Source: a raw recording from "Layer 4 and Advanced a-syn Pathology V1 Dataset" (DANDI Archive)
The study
Alpha-synuclein preformed fibrils, which seed Lewy-like aggregates, were injected into mouse primary visual cortex (V1), and neuronal calcium was imaged there in vivo months later. This Scnn1a-Cre:GCaMP8s mouse, 1004, was filmed 5 months after injection; the file does not say whether it received fibrils or was a control.

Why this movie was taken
It is one of many runs collected to follow activity in layer 4; this is a spontaneous run, with no stimulus times given. Two-photon imaging of GCaMP8s, targeted mainly to layer 4 excitatory neurons; it brightens when they fire and does not label aggregates. Left: fluorescence, fixed contrast. Right: same field, rise above each pixel's 30th percentile in this clip (dF/F), black 0% to white +153%; decreases below that baseline are not shown. Fine speckle is noise; embossed edges are tissue motion. The clip is 150 frames over 59.6 s, 0.4 s apart, each averaging 4 raw frames (10 Hz), an excerpt (raw frames 2244-2843 of 3000). Frames were rigidly aligned (largest shift 10 px) and smoothed; rigid alignment cannot correct focus changes or distortion. Bleaching is uncorrected. Spatial scale is not recorded; the view may be rotated or mirrored.

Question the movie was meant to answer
During a spontaneous run, which cells, if any, change in fluorescence, when, and are changes separate or shared across the field, as distinct from tissue motion?

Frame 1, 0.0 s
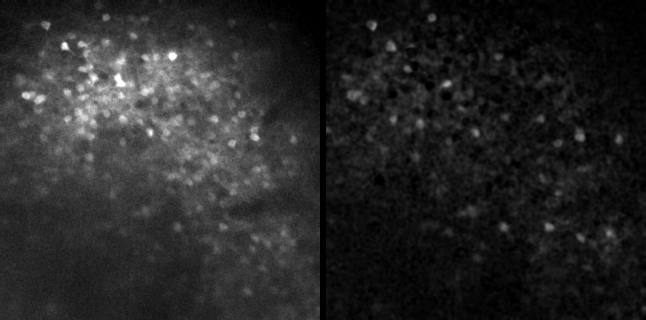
The system is a patch of mouse primary visual cortex in which mainly layer 4 excitatory neurons express GCaMP8s. These cells normally receive visual input from the thalamus, excite one another locally and pass activity to the upper layers, while inhibitory neurons, largely unlabelled here, restrain them. When a neuron spikes, calcium enters through voltage-gated channels and GCaMP8s brightens, then dims over a fraction of a second or more as calcium is cleared. With no stimulus times given, this run probes ongoing activity: whether neurons fire separately or together. Fibril-seeded alpha-synuclein could alter that balance, but this mouse's treatment is unknown and aggregates are unlabelled.

At this moment activity looks sparse and scattered. About twenty cell bodies, spread across the labelled band and into the dimmer tissue beyond it, stand clearly above their own baselines, while most neurons do not. The whole field, sparsely labelled tissue included, is also raised by roughly 14%, more like a change in overall brightness than activity in particular cells; the compact dark bodies within it are cells that do not share the rise. Resting brightness is a poor guide to firing: one of the brightest neurons shows only a weak rise, probably reflecting high expression or resting calcium. The raised signals are mostly soma-shaped, favouring calcium over motion, although one adjoining bright-dark pair is ambiguous. A single frame cannot show whether these cells are rising or decaying.

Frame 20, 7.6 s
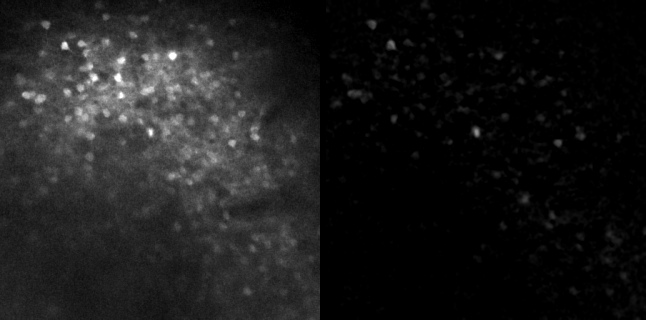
Spontaneous activity here has two parts: a few neurons changing on their own schedules, and a diffuse signal that the whole field shares. The very bright upper neuron, only weakly raised at first, climbs to a peak near 3.6 s and has fallen by 5.2 s. A neuron at the lower edge of the bright band instead fades until about 6.0 s, then jumps at 6.4 s and peaks near 7 s, probably from a burst of spikes. Two neurons raised at the start fade, one within about a second, while one upper neuron stays elevated throughout.

The diffuse signal rises to about 18% at 3.6 s, falls slightly below baseline at 5.2 s, returns at 6.4 to 6.8 s and drops again. It lifts cell bodies, neuropil and sparsely labelled tissue by nearly the same fraction, while the cells hold their places and shapes. A brief change in overall brightness, such as in illumination or detection, explains that better than displacement. Neuropil calcium is not excluded, but it would have to reach the dim tissue just as strongly. Several bodies that were dark at 0 s are now compact and bright, which slight realignment could produce.

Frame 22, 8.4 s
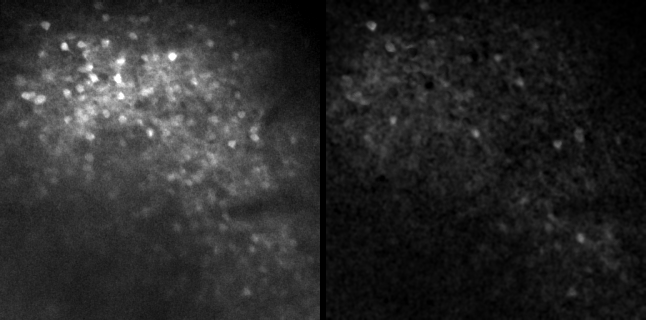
The whole field brightens abruptly here while individual neurons continue on separate courses. Through 8.0 s the diffuse signal stays near baseline and only scattered somata stand out. By 8.4 s, a single 0.4 s step, cell bodies, neuropil and sparsely labelled tissue all gain about 15 to 20% together. The cells keep their positions and shapes, so displacement does not explain it; a change in overall brightness does. Synchronous neuropil calcium would be expected to favour labelled tissue. The haze is only a few per cent stronger around the band than elsewhere, so a modest neuropil contribution remains possible. The few soma-sized dark spots are cells that do not rise as far as their surroundings, not evidence that the plane has changed.

The neuron at the band's lower edge stays bright at 8.0 s but is clearly dimmer by 8.4 s once the shared brightening is allowed for. Falling calcium as its burst eases fits. A neuron in the sparser lower patch rises by 8.4 s, well beyond the shared increase and with the tissue still in place, so spiking is the likelier cause.

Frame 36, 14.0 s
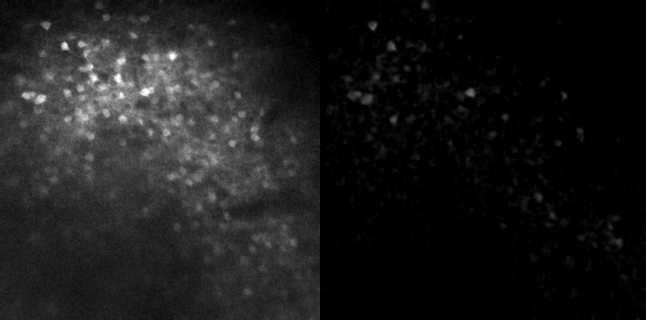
Individual neurons turn on and off here beneath a shared brightness that comes and goes. The neuron at the band's lower edge stays bright until 10.4 s, then falls by about half by 11.2 s and is low by 12.0 s. Its dip at 8.4 s was therefore not the end of the burst: GCaMP8s clears within a fraction of a second once spiking stops [PMC10060165], so the prolonged signal probably reflects repeated spiking. Another neuron inside the band rises faintly at first, then jumps at 13.6 s and stands out by 14.0 s, so the two do not share a time course.

The neuron in the sparser patch climbs further at 8.8 s and remains bright at 9.2 s after the haze disappears, favouring real calcium. Haze returns around 11.6 and 13.2 s and is gone at 12.0 and 14.0 s, again raising dim and bright tissue together while cells stay in place, so a change in overall brightness fits better than displacement. Some of the dark edges around somata come from slight misalignment. Two cells beside the dark, probably vascular cleft start at different times: one by 11.2 s, still raised when the haze clears at 12.0 s, the other from 12.8 s, still raised at 13.6 s. Separate spiking fits both.

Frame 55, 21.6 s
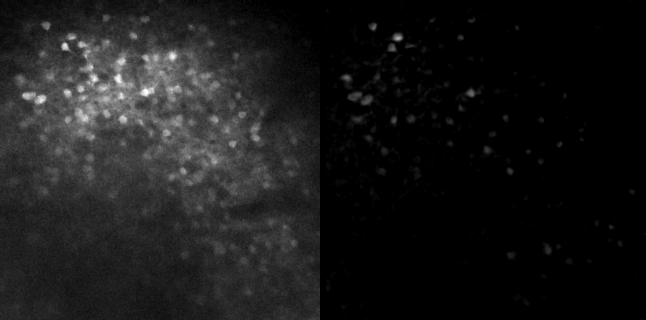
Several neurons become active on partly overlapping schedules here, while the shared brightness flickers independently of them. The haze returns at 15.2 and 16.4 s, is strongest near 16.8 s and clears by 17.6 s. It again lifts sparsely labelled tissue about as much as the band with cells in place, so it is neither clear displacement nor a population burst, although neuropil calcium may add to it.

The clearest independent change is in a neuron near the band's upper edge: it climbs from about 16.4 s, is strongly bright at 17.2 to 17.6 s, weak at 19.2 s, then bright again at 20.4 and 21.6 s. Two separate bouts of spiking fit best. One neuron further along below the band jumps at 17.2 s, while another below it and a pair in the sparser patch rise between about 14 and 17 s; all fade over the next few seconds. Because the view does not shift appreciably, spiking explains these better than refocusing. Their onsets cluster within a few seconds but do not coincide, so a modest network event is possible and unproven.

The band neuron that stood out at 14.0 s holds nearly level through 21 s once the shared flicker is allowed for, suggesting continued spiking.

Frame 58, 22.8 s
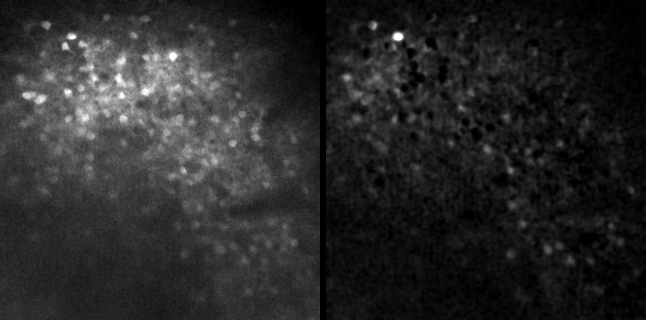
One neuron near the band's upper edge intensifies its second activity bout while the field brightens around it. Already bright at 21.6 s, it brightens further at 22.0 s and is at or near the display ceiling by 22.4 and 22.8 s, far beyond the shared increase. Successive spikes adding calcium faster than it is cleared would explain this climb. Its immediate neighbour dims over the same interval, but that cell's signal changes whenever the tissue settles by a fraction of a cell width, so the dimming is mostly realignment and cannot be counted as an opposite calcium change.

Elsewhere, faint haze at 22.0 s spreads across the field and reaches about 16% by 22.8 s in cell bodies, neuropil and sparsely labelled tissue alike. Cells keep their positions, so a change in overall brightness is likelier than displacement; the soma-shaped dark gaps are cells that rise less than their surroundings. Real neuropil calcium could add to it, but the uniform rise does not establish a shared network event. Several somata in the sparser patch look clearer during the haze mainly because everything is brighter.

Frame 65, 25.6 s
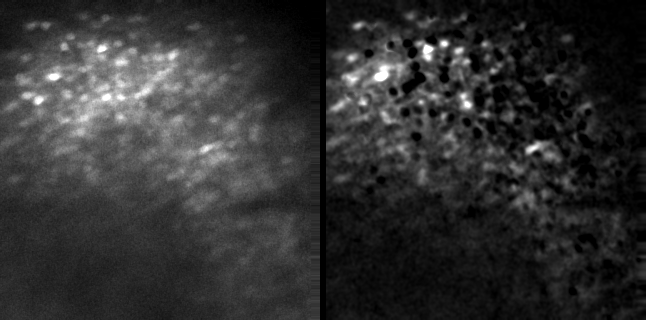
The neurons themselves largely drop out of view by the end of this interval, because the cortex moves more violently than at any earlier point. From 24.8 s somata distort, and by 25.6 s they smear into parallel streaks across the band. Dark gaps multiply where familiar cells sat, while bright bodies appear abruptly elsewhere at 25.2 s. Probably another depth, with different labelled neurons, has moved into the imaging plane. Such motion often accompanies running or grooming, and arousal could alter V1 firing, but behaviour is not shown, so these bright bodies cannot count as a population burst.

Before that, the neuron near the band's upper edge stays at or near the display ceiling through 24.4 s, including at 23.6 s when the haze almost vanishes. That strengthens the case for sustained spiking. It shrinks and dims at 24.8 s, then disappears at 25.2 s as the tissue shifts, so the end of its bout is unknown. A second neuron close beside it, just outside the band, climbs at 24.0 s and is near the ceiling by 24.4 s. That is before the somata distort, so a spiking bout is plausible, though its end is hidden too. A neighbouring pair at the band's far side stays modestly raised at 23.6 s, consistent with weaker activity.

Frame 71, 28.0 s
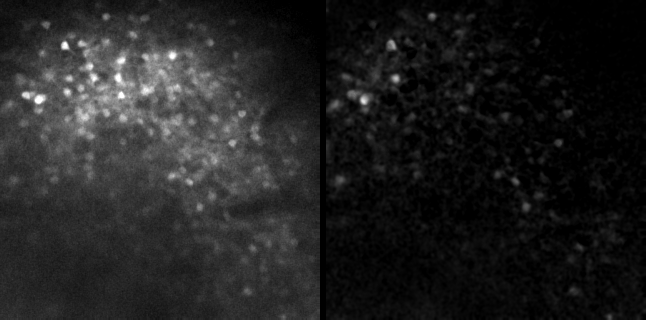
The cortex settles back toward its earlier imaging plane, and the familiar layer 4 neurons return to view. The streaks ease by 26.4 s, but haze and soma-shaped dark gaps persist, weakening until most clear between 27.6 and 28.0 s. Brain tissue recovering after a jolt would look like this. The brightest body of the displaced view, on one side of the band, shrinks and vanishes by 27.6 s as the tissue recovers, supporting the idea that it came from another depth.

Two neighbouring neurons there may be genuinely active. One appears abruptly at 27.2 s, is strong at 27.6 s and is dimmer at 28.0 s; another brightens by 27.2 s and stays raised after the haze clears. Spiking is plausible, more so for the second, although both emerged while the plane was still returning. An upper neuron passes from a partial rim to a filled body, more likely realignment than calcium. Most somata are near baseline at 28.0 s, so no lasting population event followed the movement.

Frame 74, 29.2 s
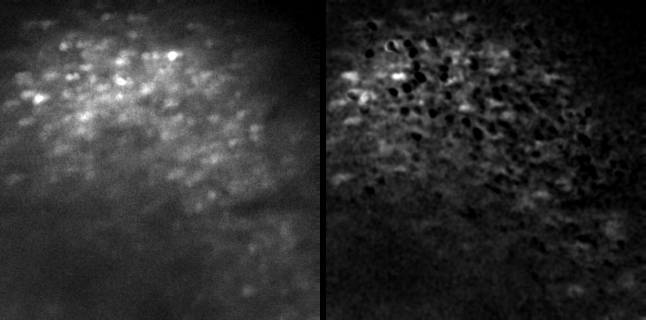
The cortex settles only briefly before moving again, and one neuron keeps a strong calcium signal through the pause. That neuron, the brighter of a close pair at one side of the band, has been raised since 27.2 s, is still strong at 28.0 s and is at or near the display ceiling at 28.4 and 28.8 s, while its partner stays less raised. A signal held this long fits continued spiking better than one burst. Faint haze and dark gaps are already returning at 28.8 s, so refocusing could contribute to the last increase.

By 29.2 s somata stretch sideways together, haze fills the band, strongest on the pair's side, and dark gaps replace many cell bodies. Shared displacement within the 0.4 s average explains this better than synchronous firing, although neuropil calcium may add to the haze. The neuron's dimming therefore cannot be read as calcium clearance, nor a nearby elongated bright spot as new spiking. The upper neuron reverts to a dark body with a bright rim, supporting the earlier realignment reading.

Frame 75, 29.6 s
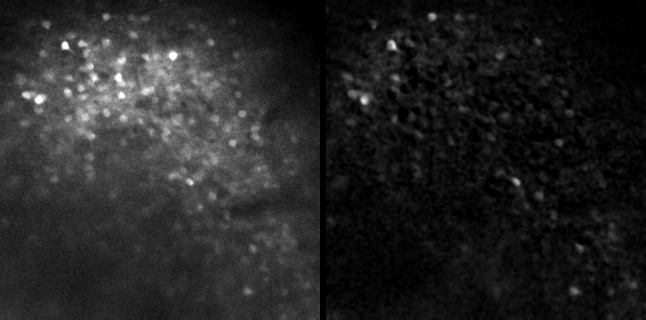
The cortex snaps back close to its usual imaging plane, and the layer 4 neurons return as compact cell bodies. Within 0.4 s the haze falls by about half, most soma-shaped gaps fill in and the sideways streaks disappear. GCaMP8s could lose much of its signal that quickly, but calcium decay would not restore cell shape, so brief displacement remains the better explanation. The faint haze that remains covers sparsely labelled tissue too, and a few dark bodies persist in the upper band, so realignment may be incomplete or those neurons may be below baseline.

The brighter neuron of the close pair is still strongly raised, and its partner modestly so. Their elevation on both sides of the jolt favours sustained calcium, probably from continued spiking. The elongated bright spot nearby has collapsed to a faint remnant, consistent with smear or another depth. The upper neuron flips from rim to filled body again, tracking the movement. A neuron at the band's lower edge and two in the sparser patch stand out, but spiking and refocusing cannot yet be separated.

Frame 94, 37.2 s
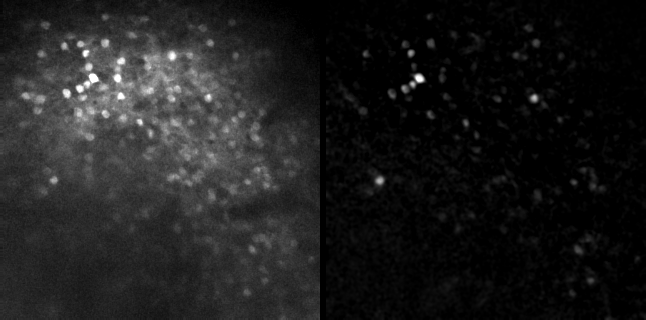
The cortex swings repeatedly between views and then settles in a sharper one, probably at a slightly different depth, so a new set of neurons stands out. Haze with dark gaps returns at 30.8 s, and at 32.4 s comes the largest displacement so far: the side holding the upper cells drops below baseline while the opposite side fills with haze and gaps. The earlier view is back by 33.6 s, the same lopsided displacement recurs at 34.8 s, and by 35.6 s most bodies are compact with little haze. Its direction is opposite to the jolts at 25.6 and 29.2 s, which raised the other side, so the cortex probably shifts both ways from its resting position.

Several neurons in the bright upper cluster sit exactly where dark gaps lay at 30.8 s. That reversal favours refocusing over a cluster-wide burst, although extra spiking in its brightest cell remains possible. The close pair, still strong at 31.2 s, and the upper neuron, at the display ceiling at 33.6 s, are near baseline by 36.0 s, so their loss cannot be timed as calcium clearance.

Between 36.0 and 37.2 s the plane looks similar, yet a neuron across the band brightens while one at its opposite edge fades. Such opposite changes fit separate spiking and calcium decay. An isolated neuron below the band stays raised, possibly from sustained activity.

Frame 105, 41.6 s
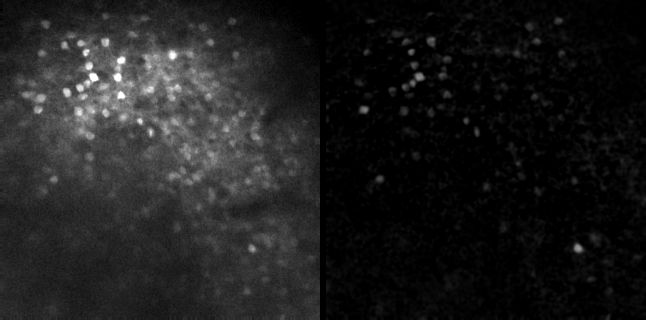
With the cortex now holding a nearly steady plane, individual neurons can be seen starting and ending activity on separate schedules. The brightest neuron of the upper cluster stays near the display ceiling through 38.0 s, then declines over about two seconds toward a moderate level, while several neighbours change less. That selective fall strengthens the case for extra spiking in this cell; the modest elevation it shares with its neighbours still fits the altered focus. The isolated neuron below the band also fades gradually, and the neuron across the band dims by 38.8 s. Declines lasting seconds probably reflect tapering spiking rather than calcium clearance alone, though slow focus drift could contribute.

Meanwhile, a cluster neuron rises at 38.0 s and slowly fades. A neuron in the sparser patch brightens sharply between 40.0 and 40.8 s and remains raised, while one at the band's far side climbs through 41.6 s. Their cell-specific rises, without strong haze or displaced bodies, fit new spiking bouts, with no sign of a field-wide burst.

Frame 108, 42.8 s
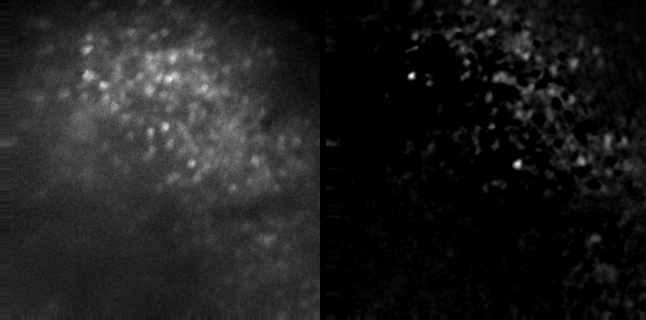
The cortex is displaced again, ending the steady view and replacing much of the layer 4 population being followed. At 42.0 s the whole field brightens by about 17% while most cells keep their shape and place, as in the earlier brightness flickers. By 42.4 s somata distort and dark gaps appear, and at 42.8 s the upper cluster is gone. Its side of the band falls below baseline while the opposite side fills with haze and soma-shaped gaps, the same pattern as at 32.4 and 34.8 s. Sideways movement combined with a change in depth fits, probably bringing the same other set of neurons into view; a synchronous silencing or burst would not rearrange cell bodies. The two brightest bodies at 42.8 s therefore cannot be counted as newly firing neurons.

The neuron at the band's lower edge that burst from 6.4 s brightens again at 42.0 s, somewhat beyond the shared increase, and is still bright but shifted at 42.4 s. A new spiking bout is plausible, though movement may contribute. The sparser-patch neuron stays raised through 42.0 s, consistent with continued spiking, then blurs and is lost as the tissue shifts, leaving the end of its bout unknown.

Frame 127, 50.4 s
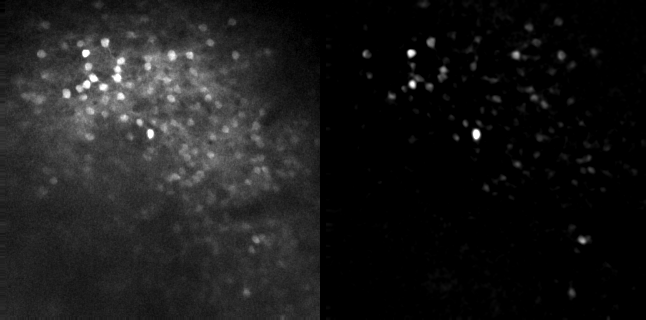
The cortex returns to a sharp, fairly steady plane by 44.0 s, so separate activity in layer 4 neurons can be followed again. The two brightest bodies of the displaced view are gone and the upper cluster is back, supporting movement rather than new firing at 42.8 s.

One neuron on the cluster's inner side is at the display ceiling at 44.0 s, then fades over several seconds while its neighbours change less, probably as spiking tapers. The lower-edge neuron, below the cluster, is also bright on return, falls by about a quarter by 45.2 s and stays moderately raised. It then roughly doubles between 49.6 and 50.4 s in the same place. Another burst of spikes fits best.

Two cluster neurons and one in the sparser patch step up over the same interval. The timing suggests a shared event, but at 49.6 to 50.0 s haze spreads, dark gaps appear on the far side of the band and the view briefly slips before sharpening again. Refocusing could therefore raise several cells at once, and a modest network event tied to the movement cannot be separated from it. The lower-edge neuron's rise is the largest and is the best candidate for calcium. Fainter haze near 46.8 s leaves cells in place, as a small brightness shift would.

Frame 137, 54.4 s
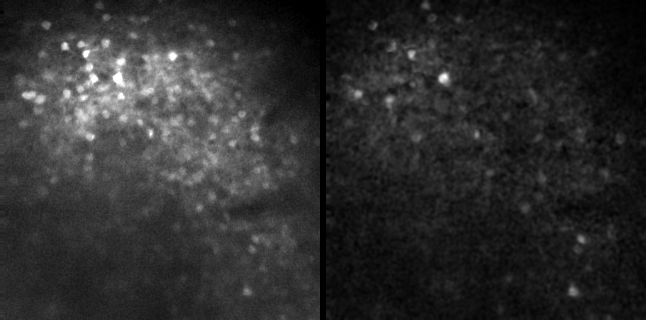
Neurons in the upper layer 4 cluster end or reduce their activity on separate schedules, until the cortex shifts again. One of the cluster cells that brightened by 50.4 s drops to a moderate level by 51.2 s, while the other dims only slightly and stays strongly raised through 53.6 s. The neuron below the cluster holds near the display ceiling through about 52.4 s, then shrinks and dims while keeping its position. Calcium clearance alone should be faster, so spiking probably continues and then tapers. The lowest neuron of the sparser patch fades by 51.2 s, as a brief burst would. These differing declines weaken the case for one shared event at 50.4 s.

At 54.0 s haze covers the field within 0.4 s, and by 54.4 s many cluster cells lose their rise and the close pair of the earlier view reappears beside the cluster. The cortex has slid back toward the plane it held at the start, rather than to an unfamiliar one, and the uniform haze is mostly a rise in overall brightness on top. The bright body on the cluster's inner side, which appears at 54.0 s, and the lowest neuron's return therefore cannot be counted as new firing, and the declining neuron's further drop is not clean clearance.

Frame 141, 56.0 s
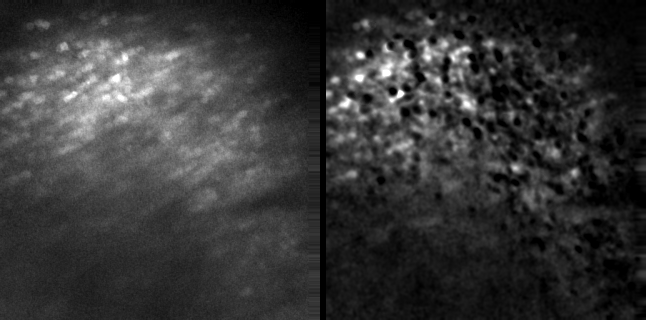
A few layer 4 neurons in the upper cluster probably fire just before the cortex lurches out of plane again. As the haze eases at 54.8 s, one cluster neuron jumps from a modest level to the display ceiling within 0.4 s and stays there at 55.2 s, while the neuron above it brightens too. GCaMP8s can rise that fast after a burst of spikes, though the tissue is also refocusing and smaller rises appear in other somata. The inner-side neuron and the lowest sparse-patch neuron stay raised through 55.2 s as the haze weakens, so I was too quick to set both aside at 54.4 s; real calcium is now more likely.

By 55.2 s somata stretch and dark gaps begin. At 55.6 s some bodies appear doubled or in a row, as one cell would if it moved during the 0.4 s average, and by 56.0 s cells smear into parallel streaks. Haze concentrates on the cluster's side of the band, with gaps dominating the other. That repeats the displacement at 25.6 s and is the reverse of 42.8 s, when the cluster's side fell below baseline. A recurring shift of the tissue explains it better than a population burst. How the active neurons' bouts end is hidden.

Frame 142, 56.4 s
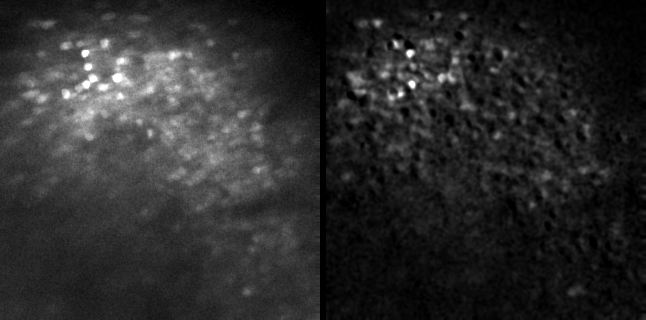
The cortex springs part of the way back to its usual imaging plane, and the upper layer 4 cluster reappears as compact cell bodies. Within 0.4 s the streaks shorten, though the band beyond the cluster is still blurred, the one-sided haze falls by almost half and many soma-shaped gaps shrink or fill in. Calcium clearance could dim the haze but could not restore cell shape, so this supports displacement rather than a population burst at 56.0 s.

Two cluster neurons stand out at or near the display ceiling while most of their neighbours are only weakly raised. Such selectivity fits recent or continuing spiking, but several cells along the cluster's edges still have adjoining bright and dark sides, so realignment is incomplete and refocusing could contribute. The inner-side neuron is bright in raw fluorescence but less raised above its own baseline than those two, and the lowest sparse-patch neuron is barely raised. Their bouts may have tapered during the jolt, although the remaining shift prevents timing that decline.

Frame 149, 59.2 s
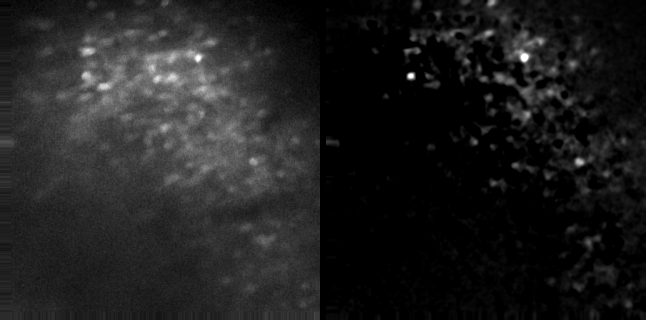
A few layer 4 neurons keep firing on separate schedules between further displacements. Haze and soma-shaped gaps build to their strongest of the clip at 56.8 and 57.2 s, with cells displaced at 57.2 s, and fall by more than half at 57.6 s. The sharper view that follows is broken at 58.0 s, when haze and dark gaps briefly return and cluster cells fade, then recovers by 58.4 s. An isolated neuron at the band's upper edge is at or near the display ceiling at 57.6, 58.4 and 58.8 s, dimming only in that slip, and one upper-cluster neuron follows the same pattern; sustained spiking fits both. The inner-side neuron is strong again at 57.6 and 58.4 s, weakening my suggestion that its bout had tapered, then dims by 58.8 s while a cluster-top neuron brightens. Such opposite changes favour calcium, though some haze is back by then and slight refocusing remains possible.

At 59.2 s the cluster side falls below baseline while the opposite side fills with haze and gaps, as at 32.4, 34.8 and 42.8 s. The large alignment shift supports displacement, so neither widespread silencing nor new firing in the two brightest bodies can be inferred. The one near the cluster was also bright at 42.8 s, as expected of a cell at the other depth.

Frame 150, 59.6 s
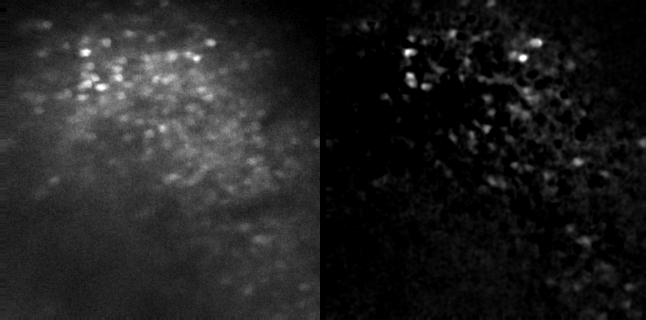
The cortex begins to swing back toward its usual plane as the clip ends, and some upper-cluster neurons return as more compact cell bodies. Within 0.4 s the haze on the opposite side eases only slightly, many soma-shaped gaps remain and few cluster cells rise above baseline, so the return is incomplete. The isolated neuron at the band's upper edge reappears strongly raised. Its elevation on both sides of the jolt fits continued spiking, although the signal between is lost. The brightest body near it at 59.2 s also stays near the display ceiling as the tissue shifts, and it was much weaker in the similar displaced view at 42.8 s, making real calcium more plausible there; a cell from another depth is still possible.

Across the clip, the best-supported activity is cell-specific bouts on differing schedules, some lasting seconds. The shared changes are of two kinds: large displacements that rearrange the cells, and brief rises of the whole field that lift labelled and sparsely labelled tissue alike while cells stay in place. Neither establishes a population burst, and a modest shared neuropil signal cannot be excluded.

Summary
Layer 4 excitatory neurons in V1 combine thalamic and local input. When they spike, calcium enters and GCaMP8s brightens; clearance then dims it. In this spontaneous run, activity was sparse and neurons followed different schedules. One at the band's lower edge jumped at 6.4 s and stayed raised until 10.4 s; the same cell, below the upper cluster, was bright again at 44.0 s and surged at 49.6–50.4 s before tapering. One near the upper edge had two bouts, at 17.2–17.6 s and from 20.4 s, remaining near the display ceiling until 24.4 s. One of a close pair stayed strong from 27.2 to about 31 s. During a steadier view from about 36 to 42 s, some neurons brightened while others faded.

The cortex also moved repeatedly, most strongly near 25.6, 32.4, 34.8, 42.8, 56.0 and 59.2 s. Haze, dark gaps and smeared somata then replaced familiar cells, mostly returning within about 0.4 to 3 s. At 59.6 s recovery was incomplete. Separately, the whole field brightened by 10–20% for a frame or two many times while cells stayed in place.

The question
The movie answers partly. It shows that some neurons change separately: the upper-edge neuron has two bouts by 24.4 s that other cells do not share, neurons change in opposite directions at 36.0–37.2 s, and the lower-edge neuron jumps at 6.4 s. Their fixed positions and time courses favour calcium over motion. In the steady views at 36.0–41.6 and 44.4–49.2 s, once the shared brightness is divided out, cell bodies are almost uncorrelated on average.

The strongest shared changes involve distorted or displaced cells and cannot count as population firing. The brief whole-field rises lift somata, neuropil and sparsely labelled tissue by nearly the same fraction without displacement, so they look like changes in overall brightness; similar flicker appears in recordings from two other mice with little motion. Neuropil calcium is not excluded. Several cells step up together at 50.0 s, but the view slips at that moment. Many onsets and endings are hidden by movement. Treatment is unknown, so nothing here bears on alpha-synuclein effects.

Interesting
1. Some neurons stay raised for seconds, including the upper-edge cell at 20.4–24.4 s. GCaMP8s decays much faster than this [PMC10060165], so sustained spiking is likely, from prolonged depolarisation or recurrent drive. Moderately sure the signal is real, unsure of its cause. Cell-attached recording during motion-corrected imaging would count the spikes.

2. One upper-band neuron is very bright in raw fluorescence at 0.0, 22.8, 29.6 and 54.4 s, often with only a modest rise above baseline, yet it can brighten further, as near 3.6 s. High expression, raised resting calcium or frequent firing could explain it. Sure of the pattern, unsure of the cause. A calcium-insensitive co-label or lifetime imaging, with electrical recording, could separate these.

3. The jolts fall into two repeating patterns. At 25.6, 29.2 and 56.0 s the cluster's side is hazy; at 32.4, 34.8, 42.8 and 59.2 s it drops below baseline and the opposite side is hazy. The cortex may tilt or shift in two opposite directions, exposing the same other cells each time. Fairly sure of displacement, guessing at behaviour. Synchronised video, running-wheel and pupil records, plus fast volumetric imaging with a calcium-independent label, would test this and expose any arousal-linked firing.

